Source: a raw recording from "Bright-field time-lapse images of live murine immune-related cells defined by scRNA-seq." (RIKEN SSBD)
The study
The depositors filmed single live mouse cells in bright field, isolated them with an automated cell picker and profiled them by single-cell RNA sequencing, which gave each cell its type. One set covers three cell lines (T cell, leukemia, hematopoietic progenitor); the other covers primary peripheral blood mononuclear cells (CD4+ T, CD8+ T and B cells).

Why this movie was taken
It is one of many such recordings, made to pair a live cell's images with its sequencing-defined type; it was not chosen for any event. It shows one primary CD8+ T cell. Greyscale transmitted light, Nikon Ti2-E inverted microscope, 20x objective, one focal plane; there is no reporter, and brightness is optical contrast that depends on focus. 30 frames, 1 min apart, 0 to 29 min. The field is 32 x 32 µm, enlarged 4x (bicubic) from 100 x 100 pixels (0.08 µm per pixel as shown), with one fixed contrast and no averaging. The crop appears to be re-centred on the cell (inferred), so travel cannot be read. Any other cell in view is of unknown type. No treatment or control is recorded; medium, temperature and substrate are unknown.

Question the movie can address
What do the cell's outline, size and internal texture look like over 29 min, and do they change?

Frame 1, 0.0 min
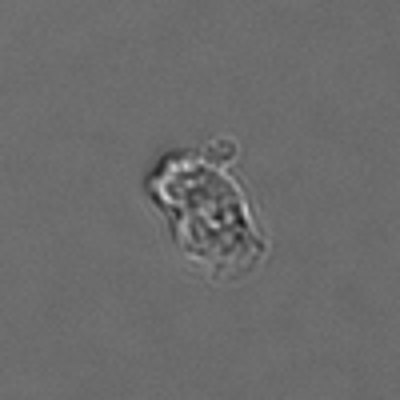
The system is a single primary mouse CD8+ T cell, a cytotoxic lymphocyte. In such cells a large nucleus is wrapped in a thin rim of cytoplasm, under a membrane supported by an actin-myosin cortex. Resting T cells are typically round, about 6-8 µm across. When they polarise, actin polymerisation pushes out a thin front while myosin contracts the rear into a uropod. Sequencing supplies this cell's identity; the movie asks whether its outline, size and texture hold steady over 29 min. With no reporter, contrast comes only from refraction and focus.

The cell is already out of its round state: it is elongated, roughly 11 by 6 µm. One end fades into a thin, faint-edged skirt, consistent with a flattened lamella, while the opposite end is compact and strongly refractile, as a thicker, contracted rear would be. This suggests front-rear polarity, but one frame cannot show direction, and because the view is re-centred on the cell, travel has to be judged against the background. A rounded knob about 2.5 µm across sits against the thicker end; it could be a membrane bleb, a uropod fragment, or an attached vesicle or platelet. The coarse mottling inside probably mixes nuclear texture, organelles and surface folds. The edge remains continuous, with no clear sign of lysis, though viability cannot be judged from this frame alone.

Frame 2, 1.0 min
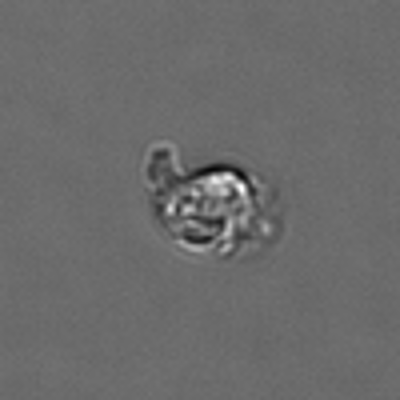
Within a minute the CD8+ T cell has reshaped itself, drawing its elongated body into a more compact form about 8 by 7 µm and replacing the broad terminal skirt with a thin, faint fringe along one flank. Against the background the cell has also shifted about 10 µm in the direction its skirt pointed, as a migrating T cell led by its lamella would, although passive drift could add to this. Its margin is now strongly refractile over a smooth arc, as expected if the same volume is packed into a thicker, rounder body, although focus could add to this. The rapid reshaping fits active actin remodelling and myosin contraction, and argues against a fixed or inert cell.

The small knob's place is taken by a stubby projection, about 3 µm long, whose base merges with the cell body. This favours a cell-derived protrusion, uropod or bleb over an attached platelet, if it is the same structure. It now lies roughly opposite the fringe, consistent with a rear projection and thin front. The cell may also have turned, but the refractile margin did not shift in step, so simple rotation does not explain everything. Internal mottling has also rearranged, probably as the nucleus and cytoplasm were squeezed into the new shape.

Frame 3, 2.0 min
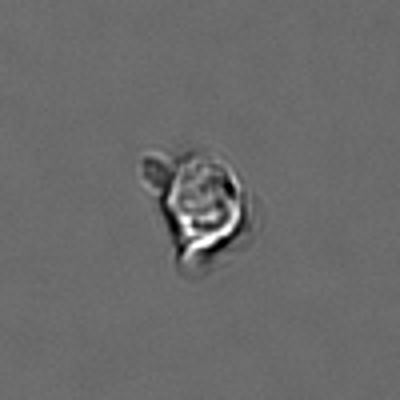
The CD8+ T cell is still remodelling its edge: it has withdrawn the thin flank fringe and now tapers to a point ending in a small, faint veil, leaving a body about 6 µm wide and 8-9 µm long. The knob has stayed on nearly the same side while the thin region moved, so the cell has probably retracted one protrusion and extended another rather than simply turned. In other T cells, such switching reflects local actin assembly competing with cortical contraction. The strongly refractile margins converging on the point suggest a thick, tensed body beside a flat protrusion, though a focus change could exaggerate this.

The knob, now oval and about 3 µm long, meets the body at a sharper boundary. This weakens my earlier case for a cell-derived projection; a necked bleb and an attached particle both remain possible. It is also no longer opposite the thin region, weakening the uropod reading. The rounded, mottled interior probably includes the nucleus.

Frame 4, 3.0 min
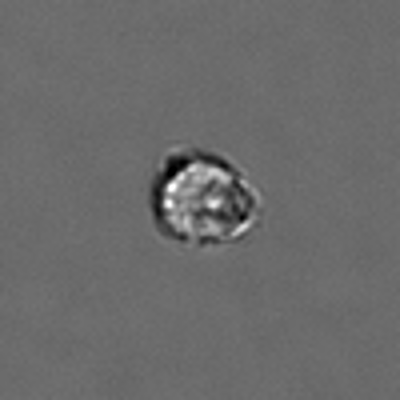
The CD8+ T cell has rounded up, taking in the tapered tip and its veil to leave a compact body about 8-9 by 7-8 µm with one blunt corner. Contraction of the cortex while actin-supported protrusions collapse is the probable cause, and such pauses between protrusions are common in other motile lymphocytes. The refractile boundary now follows most of the body, as a thicker, less spread cell would give, but a change in focus or cell height could contribute.

The knob no longer stands clear of the cell; only a small, dense bump remains near its former site. If that bump is its remnant, the cell has drawn it in, which swings the balance back toward a bleb or other cell-derived projection. A particle that detached or slipped over or under the cell is still possible. The coarse texture has rearranged again, with no sign of rupture, so the rounding looks like continued remodelling rather than lysis.

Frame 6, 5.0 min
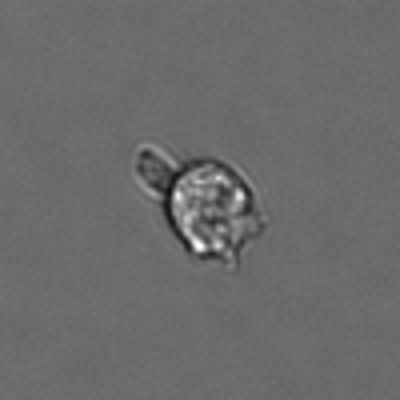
The CD8+ T cell is extending again at two opposite ends after its rounded pause. At the knob's former site, a smooth lobe about 2 µm long stands clear at 4 min and reaches about 4 µm by 5 min, while the body stays about 7-8 µm across. The other end changes from a mostly smooth edge to two short, ragged points with a thin veil between them, probably an actin-driven ruffle.

This opposition revives the uropod reading, with the lobe as rear and the ruffle as front. In other T cells a uropod is a rear projection about 3-5 µm long and up to 3 µm wide (PMC2276041), close to this lobe's size. The cell shifts less than 2 µm per minute against the background here, so no sustained advance backs the reading yet. The lobe lacks the body's coarse mottling, as organelle-poor cytoplasm would, and its lengthening favours a cell-derived extension, perhaps filled by cortical squeezing. A long attached particle tilting into view could look similar. Its return makes full detachment at 3 min unlikely, and the "drawn in" reading there is uncertain, since it may merely have been foreshortened or hidden.

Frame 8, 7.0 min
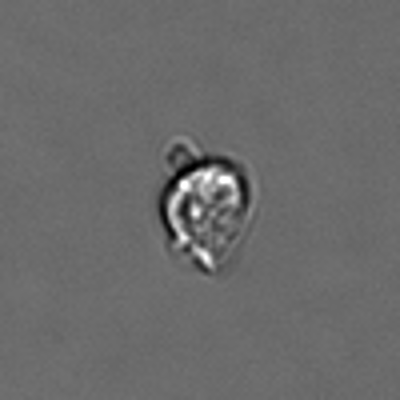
The CD8+ T cell briefly folds into two lobes, then smooths into a teardrop, so its cortex is reorganising across the whole body as well as at the tips. At 6 min a cleft separates a small lobe near the knob from a rounded bulge about 4-5 µm across, beside a faint veil that replaces the ragged points. The bulge carries coarse mottling, so it probably holds nucleus or organelle-rich cytoplasm, unlike a clear bleb. Uneven cortical contraction could pinch the body this way. The cleft is gone by 7 min, which argues against division.

The body now measures about 9 by 7.5 µm, tapering to a point opposite the knob. Weaker contrast on one flank near the tip suggests a thinner, flatter region there, although focus may contribute.

The knob shortens from about 4 to 2 µm by 6 min and stays short. Contents flowing back into the body would explain this, but tilting or overlap by the body could too, so its identity remains open.

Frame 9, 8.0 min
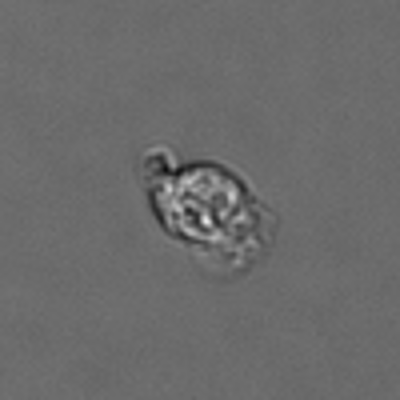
The CD8+ T cell has spread a broad, thin fan where it tapered to a point a minute ago, probably through a burst of branched-actin assembly pushing out a lamella. The faint veil spans roughly 7 µm and reaches 1-2 µm beyond the granular part of the cell. Mottled material now extends to its base, as if organelle-bearing cytoplasm had followed the front. The body and this granular zone together measure about 11 by 7 µm, and the refractile rim has weakened, as a flatter cell would give, though a focus shift could contribute.

The fan again lies opposite the knob, as the ruffle did at 5 min, strengthening the front-rear reading. The cell has shifted only about 1.4 µm against the background in this minute, so the lamella spreads without yet carrying the body forward. The knob remains about 2-2.5 µm across, but the body's dark rim, continuous beneath it at 7 min, is now interrupted at its base. That favours a cell-derived, uropod-like extension over an attached particle, although overlap could mimic continuity.

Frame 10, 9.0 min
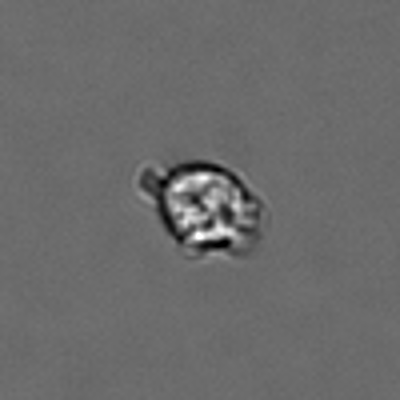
The CD8+ T cell has pulled back most of its fan within a minute of spreading it, so this lamella lasted less than two minutes. Actin disassembly at the front and cortical contraction probably acted together, as in other lymphocytes whose protrusions fail to stabilise. The body is now about 8.5 by 7.5 µm. Its thick, strongly refractile rim fits a taller, rounder cell, though the coarser internal texture suggests focus also shifted.

Withdrawal is uneven: one flank keeps a thin fringe with short parallel ridges, probably folded membrane left by the collapsing lamella. Beside it, a dense bar about 3 µm long lies between two small, pale lobes, perhaps a steep fold or locally contracted edge.

The knob persists as a smooth, straight-sided stub about 2 µm long, still roughly opposite the remaining fringe. Because the rim again runs unbroken beneath it, the interruption at 8 min was weaker evidence for cytoplasmic continuity than I suggested; a uropod-like extension and an attached particle both remain possible.

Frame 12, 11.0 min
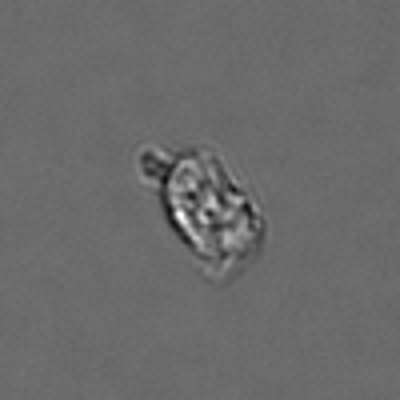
The CD8+ T cell has gone through another round-then-extend cycle, and this time its extension comes with a displacement of about 11 µm in a minute. At 10 min it is a compact body about 7.5 µm across, with only a few small pale scallops at the edge away from the knob. The dense bar and ridges have gone, which fits transient folds being smoothed out.

By 11 min the body has stretched to about 10 by 6 µm, and a faint veil reaches 1-2 µm past the granular cytoplasm at the far end. Renewed actin assembly there, with contraction along the sides, would probably narrow the cell this way. From 2 to 10 min the cell had moved less than 3 µm per minute against the background; now it jumps forward with the veil end leading, as a T cell gaining traction would. Round, non-protruding CD8+ cells in sister recordings also shift, however, so passive drift may contribute. One flank keeps a smooth, refractile rim while the other is weak and ragged, suggesting uneven thickness or tension, or tilt.

The knob lengthens to nearly 3 µm, then shortens slightly. It now projects obliquely from the shoulder near the rear-like end, off the body's long axis, where a uropod would usually lie in line with the front, but it still trails the displacement.

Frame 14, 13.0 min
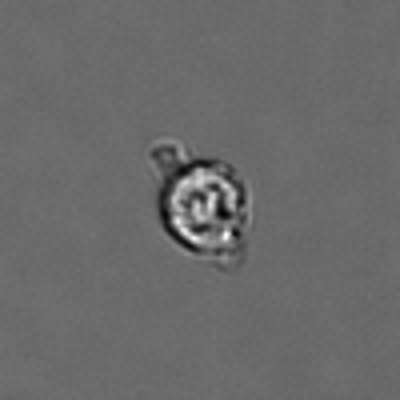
The CD8+ T cell runs through another extend-and-round cycle while shifting 8-10 µm per minute, with its thin front and knob staying at opposite ends. At 12 min the broad veil has narrowed to a ridged point in a body about 8.5 by 7 µm. By 13 min most of the point is withdrawn, leaving a body about 7.5 by 7 µm and a single pale veil 1-1.5 µm long. Cortical contraction outpacing actin assembly at the front would probably do this. The thick, nearly continuous refractile rim fits a taller cell, though focus may add to it.

The knob and the thin end swing together, one way by 12 min and back by 13 min, as if the cell pivots as a unit, and the direction of displacement swings with them. That is how a rear projection trailing a steering cell would behave, although a soft tag trailing a drifting cell would do the same. The knob also changes from a rounded lobe nearly 3 µm long to a slightly shorter stub with a flared tip. That suits a soft, membrane-bound structure, but a tilting attached particle remains possible.

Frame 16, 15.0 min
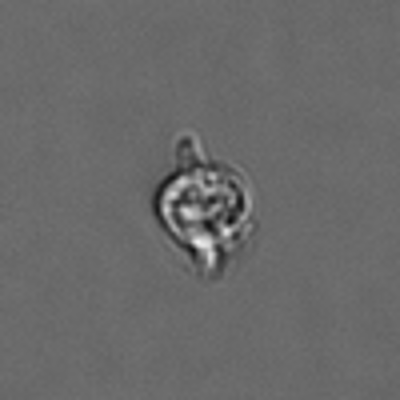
The CD8+ T cell replaces a broad, thin front with one stout protrusion, so its actin assembly has probably shifted from a spread edge to a narrow site. At 14 min the body widens away from the knob, to about 8 by 7.5 µm, and a faint veil curves round its far side, reaching 1-2 µm out. By 15 min most of that veil is gone; the body has rounded to about 7.5 by 6.5 µm and pushes out a projection about 3 µm long and 2.5 µm wide. Its strongly refractile core suggests thick cytoplasm or a steep fold rather than flat lamella, though focus could exaggerate this. A small ridge on the neighbouring flank may be leftover veil.

The new projection lies nearly opposite the knob, and the whole axis has swung again, so polarity outlasts each individual front. At 14 min straight, refractile flanks converge on the knob, as a contracted rear would look. It then narrows and lengthens from about 2 to 3 µm, supporting a uropod-like extension, but a tilting particle is not excluded.

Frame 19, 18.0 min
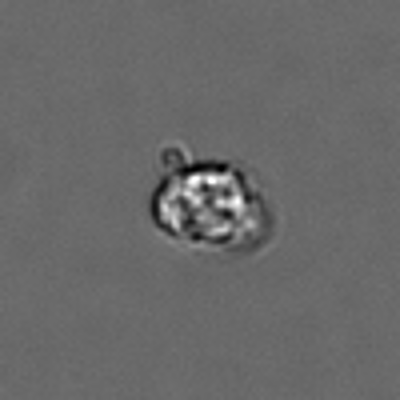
The CD8+ T cell keeps its protrusive activity at the end away from the knob, but changes the protrusion's form every minute. By 16 min the stout projection has shrunk to a ragged nub beside a faint veil, and the body has stretched to about 10 by 6.5 µm. At 17 min a narrow, strongly refractile ridge runs along one edge and juts about 2 µm past the body; by 18 min it has given way to a smooth veil about 5 µm wide, reaching 2 µm beyond a body about 8 by 6.5 µm. This alternation suggests a poorly anchored lamella that folds or lifts into a ridge, then is rebuilt by actin assembly. My 15 min idea of actin narrowing to one site is therefore less secure.

The knob goes from broad lobe to pointed tip to rounded bud about 2 µm across. A pale neck at 17 min suggests continuity with the body, but a soft attached vesicle or overlap remains possible. The knob still sits roughly opposite the veil, so the polarity persists.

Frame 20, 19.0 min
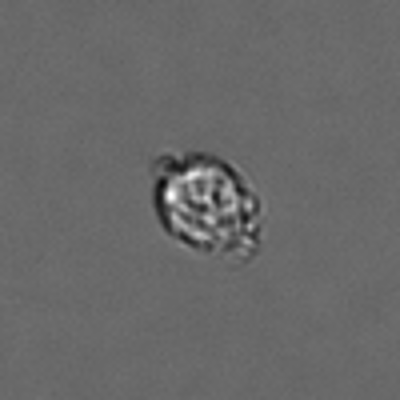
The CD8+ T cell is crumpling the smooth veil it held at 18 min: three or four small pale lobes, each about 1 µm across and separated by dense folds, now line the same end. Actin support under the lamella has probably been lost unevenly, so membrane folds back as ruffles instead of withdrawing as one sheet. Similar pale lobes followed the fan's collapse at 9 min, so this may be how the cell's fronts usually fail, although small blebs could look alike.

The body stays about 8.5 by 7 µm, and its texture becomes finer, with several roughly parallel streaks. These could be surface folds, but a focus shift probably contributes.

The knob shortens from 2 µm to a low, hooked stub whose dense edge runs into the body's rim, with a gap in the rim beside it. This fits a partly drawn-in, cell-derived extension, but tilt or overlap could produce it. It still lies opposite the ruffled end, so the broad polarity survives.

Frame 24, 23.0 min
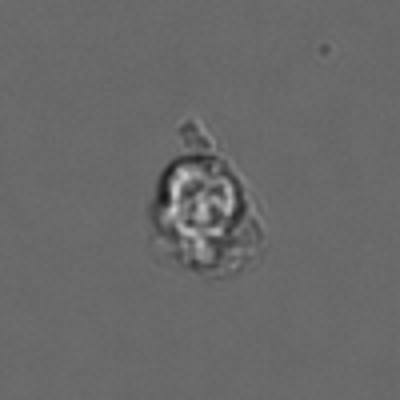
The CD8+ T cell has rebuilt its front after the ruffles collapsed, and it keeps a thin lamella there for longer than before while the cell shifts 10-14 µm per minute in the lamella's direction. At 20 min it is a compact body about 7.5-8 µm across with little veil. By 21 min a broad veil reaches about 3.5 µm out, opposite the knob. It shifts toward one flank at 22 min, and by 23 min it spans about 9 µm around that end, with mottled material extending into it. Sustained branched-actin assembly, with cytoplasm following, would explain this, although one-minute sampling could miss brief retractions.

The knob regains a length of 2.5-3 µm. At 23 min a faint straight edge runs from it along the flank to the veil, perhaps taut membrane, which would favour a cell-derived uropod; a fringe or overlap is possible.

Between 22 and 23 min a speck slips about 14 µm toward the knob side, exactly as the background does, so the speck is stationary and the cell has moved veil-first. Tracked T cells in collagen reach about 15 µm per minute (PMC2276041), so crawling could account for the speed. Some passive drift is possible, because round CD8+ cells in sister recordings shift too.

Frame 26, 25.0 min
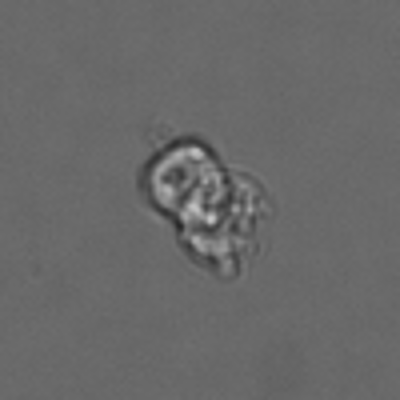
The CD8+ T cell is sustaining its front and moving cytoplasm into it, stretching further than at any earlier sampled time. At 24 min a granular front about 8 µm wide extends from a rounded body nearly 7 µm across; by 25 min the cell is about 13 µm long. Mottled material now fills much of two front lobes, one fan-like and one narrower with a blunt, refractile tip. Continued actin assembly at two sites, with rear contraction driving cytoplasm forward, would explain this. The indented flank could be a contractile waist beside a thick rear, which may hold the nucleus.

The cell shifts about 10 µm against the background by 24 min and a further 17 µm by 25 min, its largest step so far, still with the front leading. Part of the last step may come from the view re-centring on a longer shape, and passive drift may contribute. The knob stays opposite the front as the axis swings, so polarity persists. Its bright, blurred look at 24 min and faintness at 25 suggest a height or focus change, not necessarily retraction. The straight flank edge vanished by 24 min, weakening my taut-membrane link.

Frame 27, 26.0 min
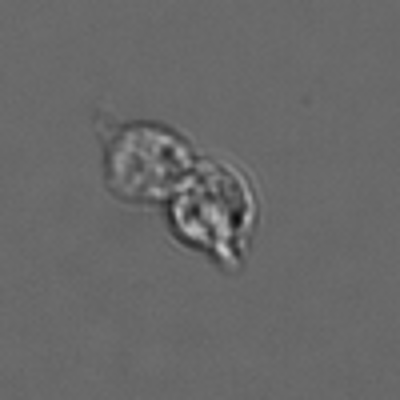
The CD8+ T cell has become an hourglass, possibly because contraction at the waist is driving cytoplasm into an inflating front. The two front lobes of 25 min have merged into one rounded lobe about 7 µm across with a crescent-shaped edge, joined by a waist about 4.5 µm wide to a rear lobe of similar size. The whole now spans about 15 µm. The strong refractile rim has weakened at the rear and strengthened along parts of the front, as expected if bulk moved forward, though tilt or focus could contribute. The nucleus may therefore be passing through the waist, which makes my rear placement at 25 min less secure.

The lobes' similar size also raises division or an overlapping second cell. The footprint has grown by about a fifth in a minute and is now about half as large again as when the cell was compact; flattening could give that, but so could an added cell. No earlier rounded mitotic stage was seen, nor a separate cell approaching across the field, although one hidden under the front would be hard to recognise. The blunt front tip narrows to a bright projection about 2 µm long. The knob persists as a faint point at the opposite end, so polarity holds.

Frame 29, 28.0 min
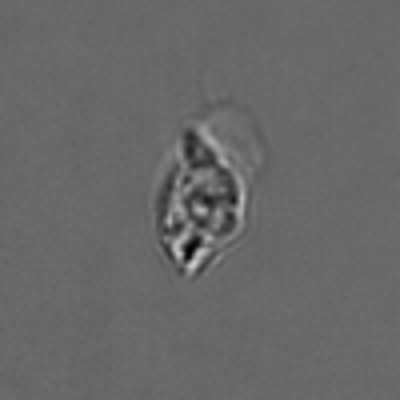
The CD8+ T cell appears to have packed most of its contents into the front and to be trailing a nearly empty rear. By 27 min the former rear lobe is a pale sac about 5 by 7 µm, while the front is a strongly refractile, mottled ball about 6.5 µm across. Rear contraction probably squeezed cytoplasm through the waist, and the nucleus is probably now in the ball. This unequal outcome weakens the division alternative I raised at 26 min.

By 28 min the body stretches to about 11.5 by 7 µm, with a dense, tapered end away from the smaller, fainter sac. The sac swings around the body, still carrying the faint knob at its far end, and it travels about as far as the body does, roughly 15 µm per minute against the background. That favours a tethered rear, though shared drift or an attached second cell would do the same. A separate dense stub appears at the junction of sac and ball at 27 min and stands out as a dense point beside the sac at 28. It coexists with the knob, so it is a new structure, perhaps a cytoplasmic remnant, a fold or a new rear projection.

The sac could instead be a bleb, a lobe lifted out of focus, or a second cell losing its contents; the body keeps remodelling, without evident collapse.

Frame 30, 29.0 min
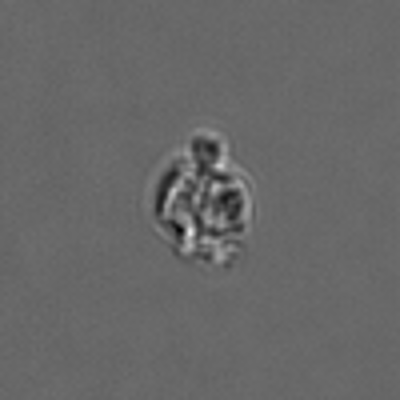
The CD8+ T cell is rounding up again. It has withdrawn its dense, tapered end, leaving a body about 8 by 8 µm with a ragged fringe of small folds there, probably another collapsed front. Strong refractile rims on both flanks fit a thicker, recontracted cell, though focus may contribute.

The pale sac and the faint knob it carried are no longer in view. The cell has shifted about 15 µm in this minute, away from the sac's side, so a sac shed onto the substrate at 28 min would now lie outside the field. Shedding is therefore enough to explain its absence, but retraction, rupture or loss of focus remain possible.

The dense point beside the sac has become a rounded knob about 2-2.5 µm across on a narrow neck, opposite the fringe. It is probably a new rear projection or the remnant of the tether, because it was visible alongside the older knob for the previous two minutes. The neck favours a cell-derived structure, but an attached particle remains possible.

Over 29 min, outline and texture changed at almost every sample, while broad polarity mostly persisted. The cell ended roughly 250 µm from its start against the background, mostly moving front-first, although passive drift cannot be separated from crawling. Continued reshaping after 27 min argues against lysis of the main body.

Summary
A CD8+ T cell changes shape when actin assembly pushes out a thin front while actin-myosin contraction rounds the body and squeezes the rear. Those mechanisms come from other work; this unlabelled movie shows only their likely results. The cell began elongated (0 min, about 11 by 6 µm), then rounded up by 3 min. From 5 to 19 min it repeatedly extended and withdrew veils, ridges and stout projections, including a fan at 8 min that was mostly gone by 9. A small knob usually lay opposite these fronts, suggesting a lasting front-rear axis. From 21 to 25 min the cell held a front for longer, and mottled cytoplasm moved into it. At 26 min it formed an hourglass about 15 µm long. By 27 min one lobe had become a pale sac still carrying the knob, while the other stayed dense and showed a new stub at the junction; the sac was no longer in view at 29 min, when the main body was compact again, about 8 by 8 µm, with a ragged fringe. Although the view is re-centred, faint background texture and a stationary speck show displacement: 6-10 µm per minute until 2 min, under 3 until 10 min, about 8-14 until 24 min, then 14-18, for a net 250 µm or so. The fronts mostly led. Round CD8+ and CD4+ cells in sister recordings also shift, in the same general direction and at up to about 13 µm per minute, so crawling and passive drift cannot be separated.

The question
Largely answered for outline, less so for size and texture. The outline clearly changes: it is elongated at 0 min, round with a lobe and ragged points at 5, compact at 13, broadly veiled at 23, hourglass-shaped at 26 and rounded again at 29. Apparent size also changes, from a body about 7-8 µm across when compact to about 15 µm long at 26 min, when the footprint is about half as large again. This need not mean a change in volume, because one focal plane gives no height, and a second cell is not excluded at 26 min. Internal texture rearranges between most samples, yet focus, tilt and surface folds can alter it too, so nuclear or organelle movement is not established. This behaviour is not universal: three other CD8+ cells from the set stayed round or only mildly lobed at the times sampled. Four cells cannot say how common it is.

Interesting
1. Individual fronts fail within minutes, but new ones usually form opposite the knob (5, 13, 15, 23, 29 min), and from 10 to 26 min the knob trails the cell's displacement, swinging as its direction swings. The polarity may be stored at the rear, with the knob a uropod; its 2-4 µm length is close to the 3-5 µm reported for T cells (PMC2276041). I am moderately confident of the axis, but not of the knob's identity, since a soft tag on a drifting cell would also trail. The rounded knob at 29 min is probably a different, newer structure. Imaging membrane dye with CD43 or phosphorylated ERM, plus a platelet marker, and tracking inert beads beside the cell to measure drift, would test this.

2. Broad fronts collapse into small folds or pale lobes (9, 19 min), possibly because adhesion is too weak to stabilise them. The pattern is fairly clear; the cause is a guess. Filming an F-actin reporter on ICAM-1 and on a non-adhesive surface, with interference reflection for contact, would test it.

3. The hourglass gives way to a pale sac that first travels with the body and is then gone (26-29 min). The cell may have squeezed its nucleus forward and shed an emptied rear, which its last 15 µm step would have left outside the field. My confidence is low, since retraction, focus loss, rupture or a second cell could explain it. Nuclear and membrane dyes with rapid z-stacks over a wider field, plus a viability dye, would separate these.

